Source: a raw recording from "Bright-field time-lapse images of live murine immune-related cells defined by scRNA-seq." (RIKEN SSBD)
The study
The depositors filmed single live mouse cells in bright field, then isolated each with an automated cell picker and profiled it by single-cell RNA sequencing, which gave its type. One set covers three cell lines (T cell, leukemia, hematopoietic progenitor), the other primary blood CD4+ T, CD8+ T and B cells.

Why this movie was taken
It is one of many recordings that pair a live cell's image sequence with a sequencing-based type; it was not chosen for an event. This cell was typed as the T cell line; the three lines were apparently imaged as a mixture (inferred from the file name). Greyscale transmitted light, Nikon Ti2-E, 20x objective, one focal plane, no reporter; brightness is optical contrast and depends on focus. 30 frames, 1 min apart, 0 to 29 min. Field 32 x 32 µm, enlarged 4x (bicubic) from 100 x 100 px to 400 x 400 px, 0.08 µm per pixel as shown, so fine detail is limited. Contrast is fixed; no frames were dropped or averaged. The crop appears re-centred on the cell in each frame (inferred), so travel cannot be read. No treatment is recorded; medium, temperature and substrate are unknown.

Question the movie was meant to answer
What do the outline, size, surface and internal texture of a live cell of this line look like in bright field, and do they change, if at all, over 29 min?

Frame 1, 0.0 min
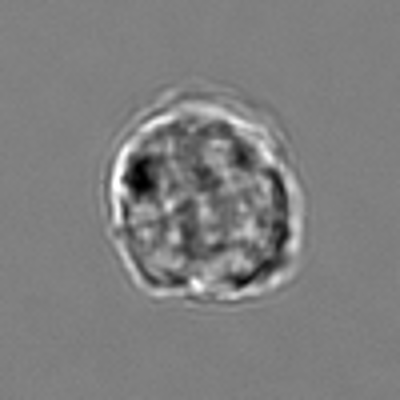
This is a single mouse T-lineage cell from a continuously growing line, unstained. A contractile actomyosin cortex under the plasma membrane sets its outline. Within it, lymphoid line cells typically carry a large nucleus in a fairly thin layer of cytoplasm holding mitochondria, vesicles and sometimes lipid droplets. Cortical tension pulls a suspended cell toward a sphere, while local actin assembly, or detachment of membrane from cortex, pushes out ruffles or blebs. The recording asks how stable that outline and interior are over 29 min in a cell whose identity comes from sequencing.

At the start the cell is rounded and about 15-16 µm across, well above the 6-8 µm usual for resting blood lymphocytes and in keeping with a growing line cell. It has no leading lamella or trailing uropod, so it is not polarised for crawling. The surface is not wholly smooth: over one shoulder, about a sixth of the outline, the rim is doubled by a faint outer contour about 1.5 µm away, probably a thin ruffle or shallow bleb, or an edge at another depth. The rim is otherwise nearly continuous, which suggests an intact membrane, though only a dye could test viability. One side is flattened, with a small refractile spot there, so cortical tension or contact may be uneven. The interior is coarsely granular, with a compact dense patch beside the cortex, possibly a vesicle or organelle cluster. No nuclear border can be traced, and out-of-focus structures may add to the mottling, so cell-cycle stage remains open.

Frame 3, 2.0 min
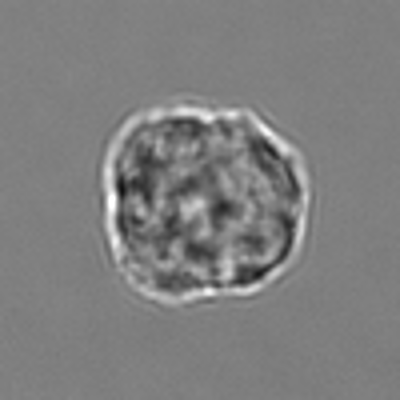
The cell is reshaping its surface from minute to minute without growing, shrinking or polarising. By 1 min the smooth arc of its outline has broken into shallow lobes separated by notches, with a blunt corner on one flank. By 2 min these have given way to a squarer contour with a straight facet and new small indentations, while the width stays near 16 µm. Uneven, shifting cortical tension, with actin-driven ruffling or low bulges where the cortex yields, would probably act at this speed. The bulges are too broad and shallow to call classic blebs, and no single front persists, so this looks like undirected activity.

The dense patch is still there at 1 min, close against the cortex, but by 2 min only diffuse mottling remains nearby. It may have dispersed or moved out of the focal plane. The granules elsewhere are rearranged too, so the cell may be rolling, which could also bring different surface contours into view.

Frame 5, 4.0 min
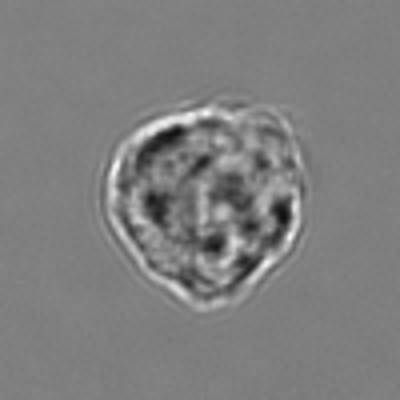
The cell's cortex is now deforming more locally, pushing out a rounded bulge on one shoulder while the far side draws into a blunt taper. At 3 min the contour is still roughly round with low corners; both features become clear only at 4 min. The bulge is about 4-5 µm across, with a thinner, fainter rim than its neighbours and a notch at its base. It is more bleb-like than the earlier lobes: pressure may be lifting membrane where the cortex is weak, although a ruffle or fold seen out of focus could look similar. The taper is not yet evidence of a uropod, since one frame cannot show lasting polarity. Overall width stays at 15-16 µm, so there is no sign of net swelling or shrinkage.

The interior keeps much of its pattern between 3 and 4 min, turned by no more than a few degrees. The cell therefore did not roll far in that minute, and the shoulder bulge is more likely a true protrusion than another contour turned into view. A compact dense patch lies about 2.5-3 µm inside the edge at 3 min and remains, more diffuse and about 1 µm away, at 4 min, when others stand out. A vesicle or organelle cluster would fit; whether it is the patch of 0-1 min is uncertain.

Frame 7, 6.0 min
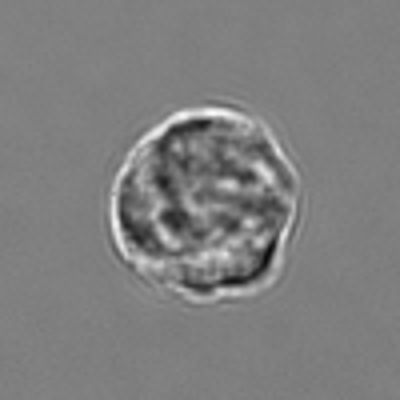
The cell's cortex keeps yielding at one place and recovering at another, so its protrusions are short-lived. The shoulder bulge, indistinct at 3 min, has flattened by 5 min. The opposite taper has meanwhile rounded into a knob about 5 µm wide between shallow indentations, and a smaller bump has formed on the flank. By 6 min the knob has given way to a broader lobe set off by a concavity, while the far side is a smooth arc. Turnover within a minute or two fits blebs that actomyosin re-forms under and retracts. In Arp3-depleted T cells, blebs about 3 µm wide expand in about 19 s and retract in about 32 s (PMC7028084), so one-minute sampling could catch such a bleb only once. The lobes here are wider, and ruffles or rolling could look alike. The taper was not a lasting uropod, and width stays around 15-17 µm.

A dark crescent lies under the thick rim of one side at 5 min, then under the new lobe at 6 min, as a steep edge could produce optically. A separate dark body about 3 µm inside the edge at 5 min, close to where the 4 min patch lay, is not explained by that edge effect and may be a vesicle or organelle cluster.

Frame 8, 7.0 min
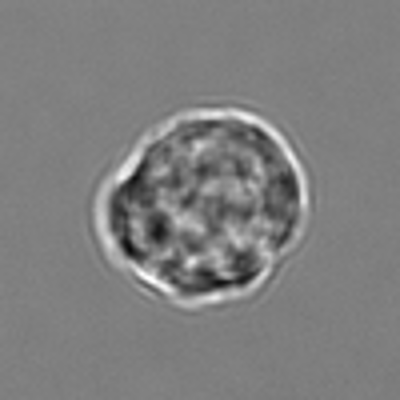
The cell's cortex is recovering on one flank while it yields on the opposite one, so the surface activity continues without settling on a front. The flank that was indented beside the lobe at 6 min has filled out into a smooth arc by 7 min. The lobe itself is smaller and still set off by a notch, which fits partial retraction by re-formed cortical actomyosin. Across the cell a low bulge about 7 µm long, with a thick, soft rim, now sits between two flatter stretches. It could be membrane pushed out where the cortex is weak, or a ruffle lying out of focus. The bulge stretches the cell to about 17 µm along that axis, without clear net swelling.

A dark body about 2 µm across, well inside the cortex, appears in both frames, shifted by under 2 µm. It may be one structure, perhaps an organelle cluster, but the cell holds so many dark bodies that a neighbour could match by chance. The rest of the interior does not clearly match across this minute, so rolling or a focus change remains open. A faint curved boundary deeper inside could be nuclear envelope, but one frame cannot establish that.

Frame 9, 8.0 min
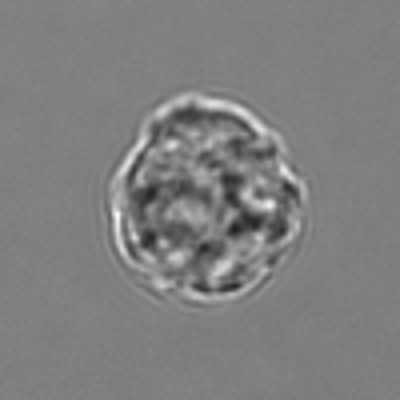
The cell's cortex has drawn in the bulge seen at 7 min and is yielding in new places, so its protrusions are still turning over within about a minute. The bulging flank is now a straighter edge and a smooth arc, while a broad cap about 9 µm across has risen on the adjoining side between two shallow shoulders. A small angular corner has also formed on the flank opposite the old bulge. The long axis has switched direction at 16-17 µm, which fits redistribution of a similar volume better than swelling, though rolling could also turn the shape.

Beneath the former bulge the rim is doubled, perhaps a membrane fold or a second edge at another depth. The interior is strongly rearranged: a bright curved structure flanked by dark patches appears near the angular corner, and the dark body is smaller or replaced. The curved boundary suggested as nuclear envelope is not recognisable in the same place, so that reading is weakened. Organelle movement, rolling or a focus shift could explain this.

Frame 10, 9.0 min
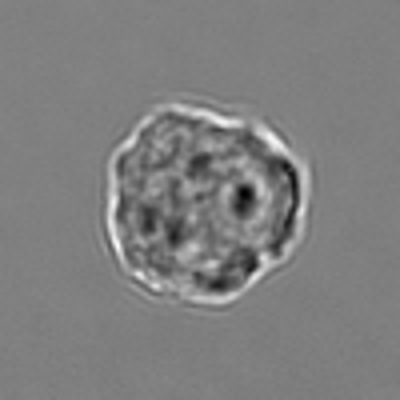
The cell's cortex has pulled in the cap that rose by 8 min and is yielding on the neighbouring flank, so each protrusion still lasts only a minute or so. The cap is now a nearly straight, slightly dented edge. The small angular corner has widened into a smooth bulge about 9 µm long, ending in a notch, with a dark crescent beneath its rim. Local retraction by actomyosin and outward pressure where the cortex is weaker would probably do this, though rolling could bring a different contour into view. Width is about 16 µm along both axes, so volume has probably been redistributed rather than gained.

The interior now looks finer and more even, with one dark body about 1.5 by 2 µm inside a pale halo, and smaller dark patches farther across the cell. The haloed body lies where the bright curved structure was, so it may be the same object at another focal depth. A nucleolus, a vesicle or a lipid droplet could look like this; without a traceable nuclear border, none can be chosen.

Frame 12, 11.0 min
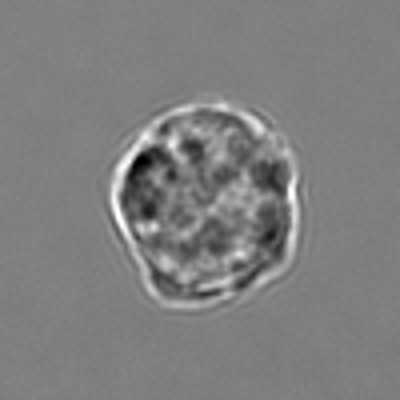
The cell's cortex has again switched where it yields, first to the flank opposite the 9 min bulge and then to one end. By 10 min the old bulge has smoothed away, and a new one about 7 µm long, with a notch at its upper shoulder and a dark crescent under its rim, occupies the opposite flank. By 11 min that notch has gone, while a blunt lobe about 7 µm wide protrudes at the end, beside an indented flank. A thin line runs inside the lobe's edge: this could be old cortex left behind as membrane detached, as in blebs of other cells, or a fold at another depth. The cell is now about 15 by 16 µm, so there is no sign of swelling or lasting polarity.

The haloed dark body is not recognisable by 10 min. A dark patch well across the cell then lies only about 1 µm from one already present at 9 min and may be the same structure, but it is unrecognisable at 11 min. The general pattern matches poorly across both minutes, which fits rolling or focus change better than organelle transport alone and offers no support for a nucleolus.

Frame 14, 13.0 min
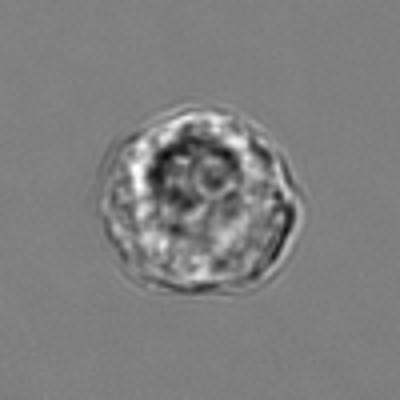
The cell's surface is drawing its end lobe back in while yielding again beside it. By 12 min the lobe has shrunk to a thin, pointed flap about 5 µm long, and a second low flap has risen on the adjoining flank. Both look smooth and free of granules outside a dark inner line, which strengthens the bleb reading: cytosol can enter a bleb before organelles do. Thin actin ruffles would also exclude organelles. By 13 min the end is flattened and the flank forms a blunt corner over a dark crescent. The cell measures about 15 by 16 µm, without evident swelling.

The interior changes most between 12 and 13 min. A dark arch nearly 7 µm across now encloses a ring about 3 µm wide with a dark centre. A vacuole, part of the nucleus with a nucleolus, or a bleb seen face-on could each look like this. The outer rim has also become fainter, so a change in focal level or rolling probably contributes, and one frame cannot show that a new organelle formed.

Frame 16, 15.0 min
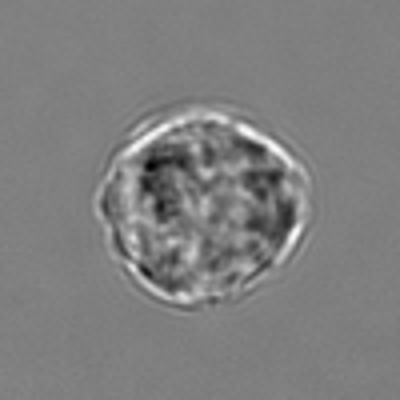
The cell's cortex is yielding on the flank opposite the 13 min corner, while that corner persists in a blunter form. By 14 min the newly yielding flank has rounded out above a notch. By 15 min it has narrowed to a low lobe about 4 µm long, with a relatively clear strip between its edge and the granular interior. That fits a shallow bleb, or a ruffle, that actomyosin has begun to confine. At 14 min a faint second contour also stands more than 1.5 µm outside parts of the end opposite the previously flattened one, perhaps a thin ruffle or empty bleb; it has mostly gone by 15 min. The cell spans about 16-17 µm, but a sharper rim makes the small apparent gain weak evidence of swelling.

Unusually, the interior holds its arrangement from 13 to 15 min: the dark mass on one shoulder of the arch stays within about 1 µm, with little rotation. The cell therefore did not roll far, and the surface changes of these minutes are more likely real protrusion and retraction. The ring is an oval by 14 min, displaced about 2 µm toward the cortex, and is unrecognisable by 15 min, so transport or a focal change explains its loss better than rolling. The arch itself has become patchy and does not establish a nuclear border.

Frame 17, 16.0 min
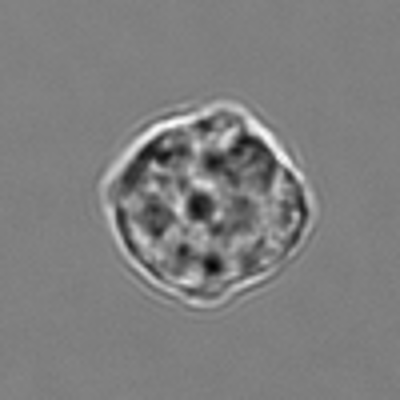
The cell's cortex has confined and drawn in the 15 min flank lobe, while yielding at both ends. That flank is now a smooth, nearly straight edge, and a blunt cap about 5 µm wide has risen at one end, with a smaller bump about 3-4 µm wide opposite. Four rounded corners joined by straighter facets give the cell an angular outline, probably because taut actomyosin cortex alternates with weaker spots where pressure or actin pushes the membrane out. With protrusions at both ends, there is still no single front, and a span of 16-17 µm gives no sign of swelling.

Inside, discrete dark bodies replace the diffuse patches. The clearest is round, about 2 µm across, near the centre in a partial pale halo; another lies close to the cortex. Vesicles or lipid droplets fit this scatter, while a nucleolus remains possible for the central one. The sharper interior and more continuous rim suggest a focus change or rolling, so these bodies need not be new.

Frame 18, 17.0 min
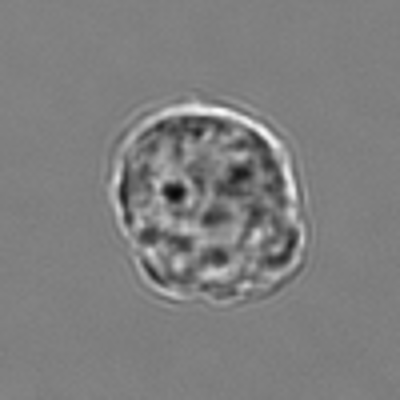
The cell's cortex has smoothed over about half the outline while yielding around the opposite end, so surface activity is now concentrated on one side. The blunt cap and angular corners of 16 min have become a continuous arc, as expected if actomyosin drew the cap in and evened out tension. The other end is scalloped into a broad lobe about 7 µm wide over a dark crescent, a small bump, and a low bulge beyond a notch. Neighbouring blebs or ruffles fit this, but one frame cannot establish polarity, and rolling could also bring this contour into view. At about 15 by 17 µm, the cell shows no swelling.

The darkest haloed body may be the central one of 16 min, displaced a little over 2 µm toward the cortex, and a fainter body lies under 1 µm from the one formerly near the cortex. Because the cell holds many dark bodies, neighbours at such distances can match by chance, and the interior as a whole does not match across this minute. Organelle movement, rolling or a change of focal depth therefore remain open. A vesicle or lipid droplet is plausible; a nucleolus is not excluded.

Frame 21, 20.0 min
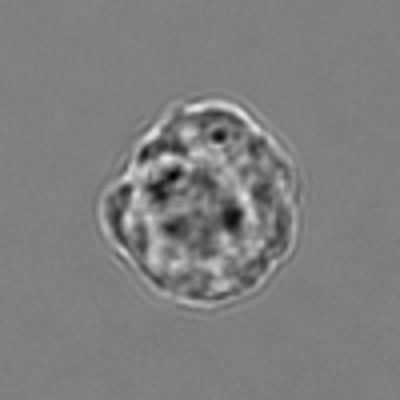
The cell's cortex keeps moving its weak spots, so the one-sided activity at 17 min did not become a lasting front. By 18 min the scalloped end has pushed out a lobe about 6 µm wide. Its faint rim and fine granules beyond a dark inner band fit a bleb already entered by cytoplasm, or a fold. At the same time a thin, granule-free veil stands 2-2.5 µm off the opposite flank along nearly a third of the outline, too far out to be the rim's ordinary diffraction fringe. A broad bleb still empty of organelles or a thin actin-rich ruffle would fit. By 19 min both have gone, and a narrower second contour lies 1.2-1.5 µm outside another side. By 20 min a new lobe, with a pale inner line, bulges from the flank that carried the veil. The granular body remains about 14-17 µm across, without swelling.

At 20 min pale arcs partly enclose a central region about 9 µm across with several dark bodies, possibly the nucleus with nucleoli or heterochromatin, though rolling or refocusing could produce this view. A haloed body about 1 µm wide near the cortex, with a similar one seen there at 18 min, lies outside it, favouring a vesicle or lipid droplet.

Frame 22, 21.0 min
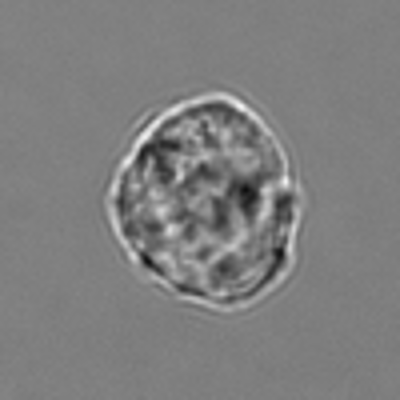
The cell's cortex has drawn in the lobe of 20 min while yielding on the opposite flank, so its protrusions still turn over within about a minute. The former lobe and the notches beside it are now a nearly continuous smooth arc, as expected if re-formed actomyosin cortex pulled the membrane back. Opposite, a low bulge about 6 µm long starts at a sharp notch, with a dark band under its edge. A shallow bleb or ruffle would fit, as would a fold rolled into view. The cell is slightly longer, about 15 by 17 µm, probably by redistribution rather than swelling.

The largest dark body may be that of 20 min, displaced about 2 µm toward the bulging flank and still bordered by a pale arc on its outer side. If so, that shared shift would favour a real internal boundary, perhaps nuclear envelope, but the match could be chance and the arcs on the other side are lost, so the region cannot be outlined. The small haloed body has also gone, probably through rolling or a focus change.

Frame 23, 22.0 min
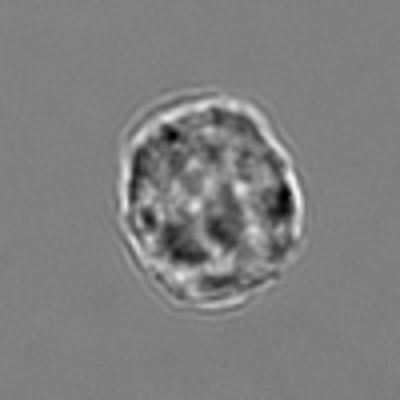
The cell's cortex has pulled in most of the 21 min flank bulge, while yielding at the adjoining end. The sharp notch has opened into a shallow dip above a smooth arc, as expected if actomyosin re-formed and retracted the membrane. At the end, a low cap about 8-10 µm wide now lies beyond a broken dark inner line. A shallow bleb would fit, but so would a fold rolled into view. The cell remains about 15 by 17 µm, so its surface is remodelling without evident swelling.

Inside, a dark body about 1-1.5 µm across with a pale halo sits near the cortex. It lies about 9 µm from the small haloed body of 20 min, so it is probably a different body unless the cell rolled far between. A vesicle or lipid droplet could look like this. The largest dark body of 21 min has two possible successors, one beside the cortex and one deeper, and its pale arc is gone. The nuclear-envelope reading is therefore weaker; the thicker rim suggests that focus changed too.

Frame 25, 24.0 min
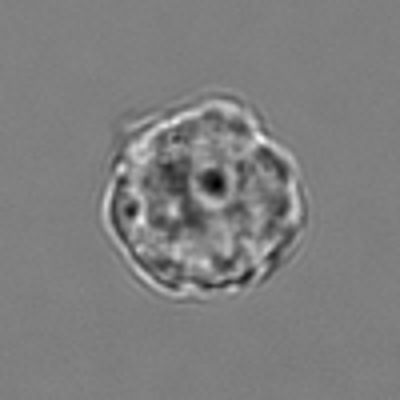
The cell's cortex has withdrawn the 22 min end cap and is yielding at the opposite end, so weak spots still move around the surface without forming a front. By 23 min the cap has narrowed into a smooth taper, while the far end is dented between two shoulders. By 24 min one shoulder has become a rounded lobe about 5 µm wide above a sharp notch, fitting a bleb or ruffle. The former cap is shorter and finely scalloped, as membrane might wrinkle when actomyosin retracts it. The cell is rounder, about 16 µm across, without evident swelling.

A small dark body with a pale border lies near the same cortex at 22, 23 and 24 min, moving about 1-1.5 µm each minute. It may be one vesicle or lipid droplet, but the rest of the interior does not match across these minutes, so rolling cannot be excluded and different bodies may share the place. Near the centre, a dark body about 2 µm wide has a complete pale ring at 24 min. It resembles the 12 and 17 min bodies, but its link to them is unproven. A droplet, vacuole or nucleolus brought to a different focal depth could look like this.

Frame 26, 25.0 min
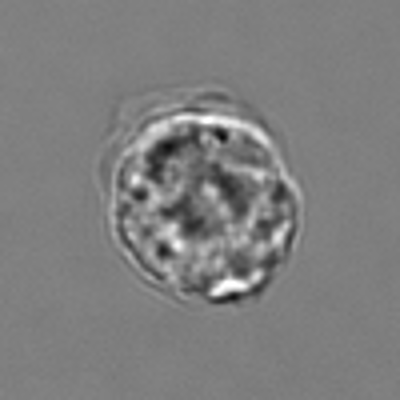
The cell's cortex has pulled in the 24 min shoulder lobe, but a thin veil now extends from that end and around the adjoining flank. The main rim there is a smooth arc, as retraction by re-formed actomyosin would leave it, and the sharp notch is now a shallow dip farther along. Outside it, the veil reaches 2-3 µm, with a faint edge and no granules. A broad, organelle-free bleb or a thin actin-rich ruffle could look like this, as with the veil of 18 min; a short faint line outside the same flank at 24 min may be its beginning. The granular body is about 15-16 µm across, so the extra outline need not mean swelling. At the opposite end, a strongly refractile crescent replaces the scalloped edge, perhaps folded membrane.

A small dark body lies about 1.5 µm from the haloed one of 24 min and may be the same vesicle or droplet, though a neighbour could match by chance. The central ringed body is unrecognisable; a smaller dark body near the cortex is an uncertain match, so transport, rolling or defocus remain possible.

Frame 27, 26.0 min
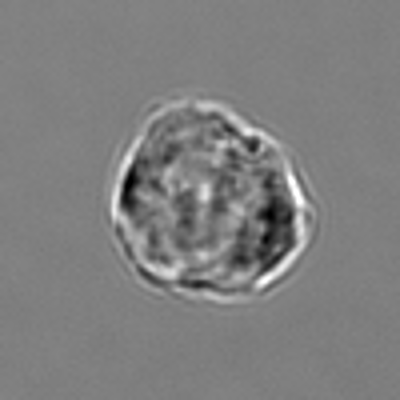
The cell's cortex has taken back the 25 min veil within a minute, while the end beneath it now protrudes as a blunt lobe about 7 µm wide, ending in a notch. Fine texture reaches almost to the lobe's edge, so cytoplasm may have followed the membrane into part of a bleb; a ruffle folding back, or rolling, would also fit. On the adjoining flank, a corner has formed above a straight facet, with a tiny, faint blister outside it, probably where taut cortex meets a weaker spot. The refractile crescent at the opposite end has become a shallowly dented edge, suggesting that it was a transient fold. At about 16 µm across, the cell has not swollen.

Inside, pale arcs partly enclose a region about 8 µm wide, resembling the 20 min view. That modestly revives the nuclear reading, though the boundary is incomplete. The small haloed body is no longer identifiable. A dark body beneath the notch could be the 25 min body near the cortex, displaced nearly 3 µm, but rolling or defocus leaves that uncertain.

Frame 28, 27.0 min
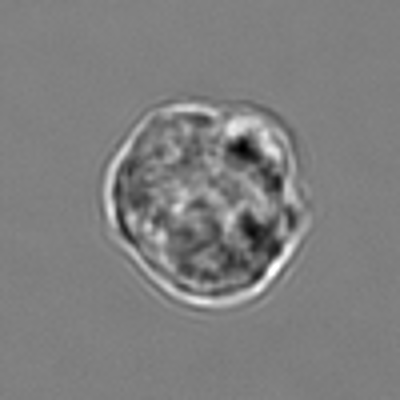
The cell's cortex is yielding beside the 26 min lobe, which is drawn back into a flatter arc. The notch that ended the lobe and the flank beyond it now swell into a rounded protrusion about 7 µm wide, with a new notch at its base. Its faint rim encloses a bright, granule-free crescent over a strongly dark mass, as expected if pressure lifted membrane there before organelles could enter. A ruffle or fold rolled into view remains possible. Farther along, the tiny blister has become a pointed flap reaching 1-2 µm beyond the main body, probably a small membrane fold or ruffle. The dented opposite end is now a smooth arc, and at about 16 µm across the cell has not swollen.

The dark mass lies within about 1 µm of the body formerly under the notch, but is much larger, so a steep bleb edge may add to it. The pale arcs suggesting a nucleus are unrecognisable, weakening that reading again; rolling or refocusing could explain their loss.

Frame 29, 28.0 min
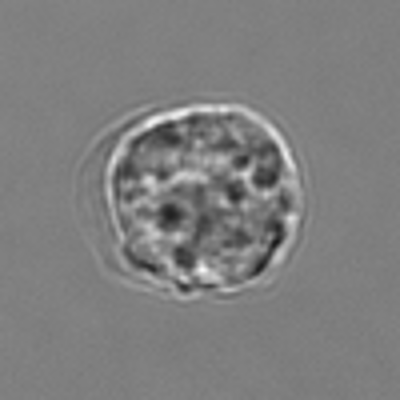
The cell's cortex has pulled in the 27 min protrusion and flap, leaving a smooth arc there, while a wide, thin veil has spread from the opposite flank within a minute. The veil runs around a quarter to a third of the outline and reaches about 2.5 µm beyond the main rim, with a faint, smooth edge and no granules. It resembles the 18 and 25 min veils, so such sheets recur. A broad bleb still empty of organelles or a thin actin-rich ruffle would fit; its low contrast suggests little material, or an edge away from focus. The granular body remains about 15-16 µm across, without evident swelling.

The large dark mass under the old protrusion has gone, leaving only small bodies nearby, which supports a steep bleb edge having exaggerated it. Elsewhere, several discrete dark bodies 1-2 µm wide and a larger oval with a pale border have become visible. Vesicles or droplets fit this scatter, with nucleoli possible for deeper ones, but rolling or refocusing probably exposed them.

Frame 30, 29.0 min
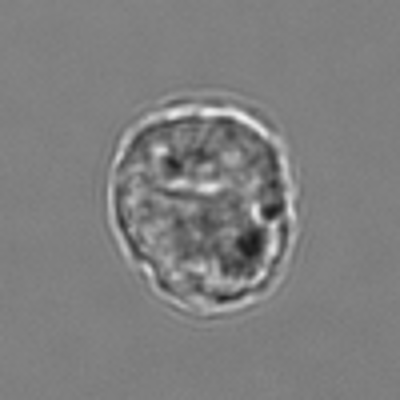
The cell's cortex has taken back the 28 min veil within a minute, leaving a smooth rim on that flank, while the adjoining end now swells into a broad lobe about 10 µm wide. A notch marks one shoulder, and a pale inner line runs 1-2 µm beneath part of its edge. This could be membrane lifted from older cortex as a shallow bleb, or a fold rolled into view. At about 15 by 16.5 µm, the cell has probably redistributed its volume rather than swollen.

A refractile bar about 5 µm long lies close to the pale arc of 28 min, so an internal boundary, perhaps a nuclear fold, is possible but unproven. Most scattered bodies have given way to finer texture and two dark ones near the lobe, probably partly through rolling or refocusing.

Over 29 min this cell kept its size and roughly round form while its surface remodelled continually, without a lasting front or visible division.

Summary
This T-line cell keeps a roughly constant projected size, varying by about 6% between frames, while its surface is continually remodelled. In other cells, a contractile actomyosin cortex rounds the cell, pressure or actin assembly pushes membrane out where the cortex yields, and re-formed cortex pulls it back. The movements here fit that cycle, though neither actin nor pressure was measured. The cell starts nearly round at 0 min, with a faint second contour over one shoulder. A bulge rises on one shoulder by 4 min and has flattened by 5 min; a broad cap at 8 min is drawn in by 9 min; and a lobe at 11 min shrinks to a flap by 12 min. The outline becomes angular at 16 min, and activity is one-sided at 17 min, but no front lasts: each outline resembles the next only weakly, and not the one after that. Thin veils stand 2-3 µm off the cell at 18, 25 and 28 min, each gone from its place a minute later; narrower outer contours show at 0, 14 and 19 min. At 29 min the cell is again smooth over much of its outline, with one broad lobe. Its interior keeps its arrangement clearly only at 3-4 and 13-15 min; otherwise its view changes, probably partly through rolling or refocusing. No division, sustained polarity or evident swelling was seen.

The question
The movie answers it partly. For this one cell, size and general form are clear: it is roughly round and stays about 14-17 µm across, as the 0, 8, 16, 24 and 29 min frames show. The surface clearly changes, alternating between smooth arcs (17, 29 min), a broad cap (8 min), angular corners (16 min), lobes with notches (24 min) and thin veils (18, 25, 28 min). The interior is granular, with discrete dark bodies, some haloed (16, 24 min), and its pattern changes. One focal plane cannot usually separate organelle movement from rolling or defocus, and the nucleus is never reliably outlined. One cell also cannot establish what is typical of the line: two other recordings of this line kept their outlines longer, though their focus differed.

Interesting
1. Thin, granule-free veils spread at 18, 25 and 28 min and had left their places within a minute. They lie well beyond the rim's usual fringe and could be broad blebs or actin-rich ruffles. I am fairly confident of the event but not its mechanism. Imaging labelled actin and membrane every few seconds would help: an initially actin-free edge favours a bleb. Arp2/3 inhibition alone could mislead, because partial loss of Arp2/3 activity itself triggers blebbing in primary T cells (PMC7028084).

2. The yielding site often shifts to the opposite or adjoining flank (7-8, 10-11, 20-21 min). Local retraction might redirect pressure, or rolling might mimic switching. At 3-4 and 13-15 min the outline changed while the interior kept its arrangement, so rolling is not the whole explanation. Confidence is low to moderate. Three-dimensional imaging with a surface landmark would separate these, and myosin inhibition would test the role of contraction.

3. A small haloed body lay near the same cortex from 22 to 24 min, while a deeper one had a complete ring at 24 min. The first may be a vesicle or droplet; the second could be a droplet, vacuole or nucleolus. With so many dark bodies in view, following one from minute to minute is unreliable, and confidence in the identities is low. Faster z-stacks with lipid and DNA dyes plus a nucleolar marker would decide.

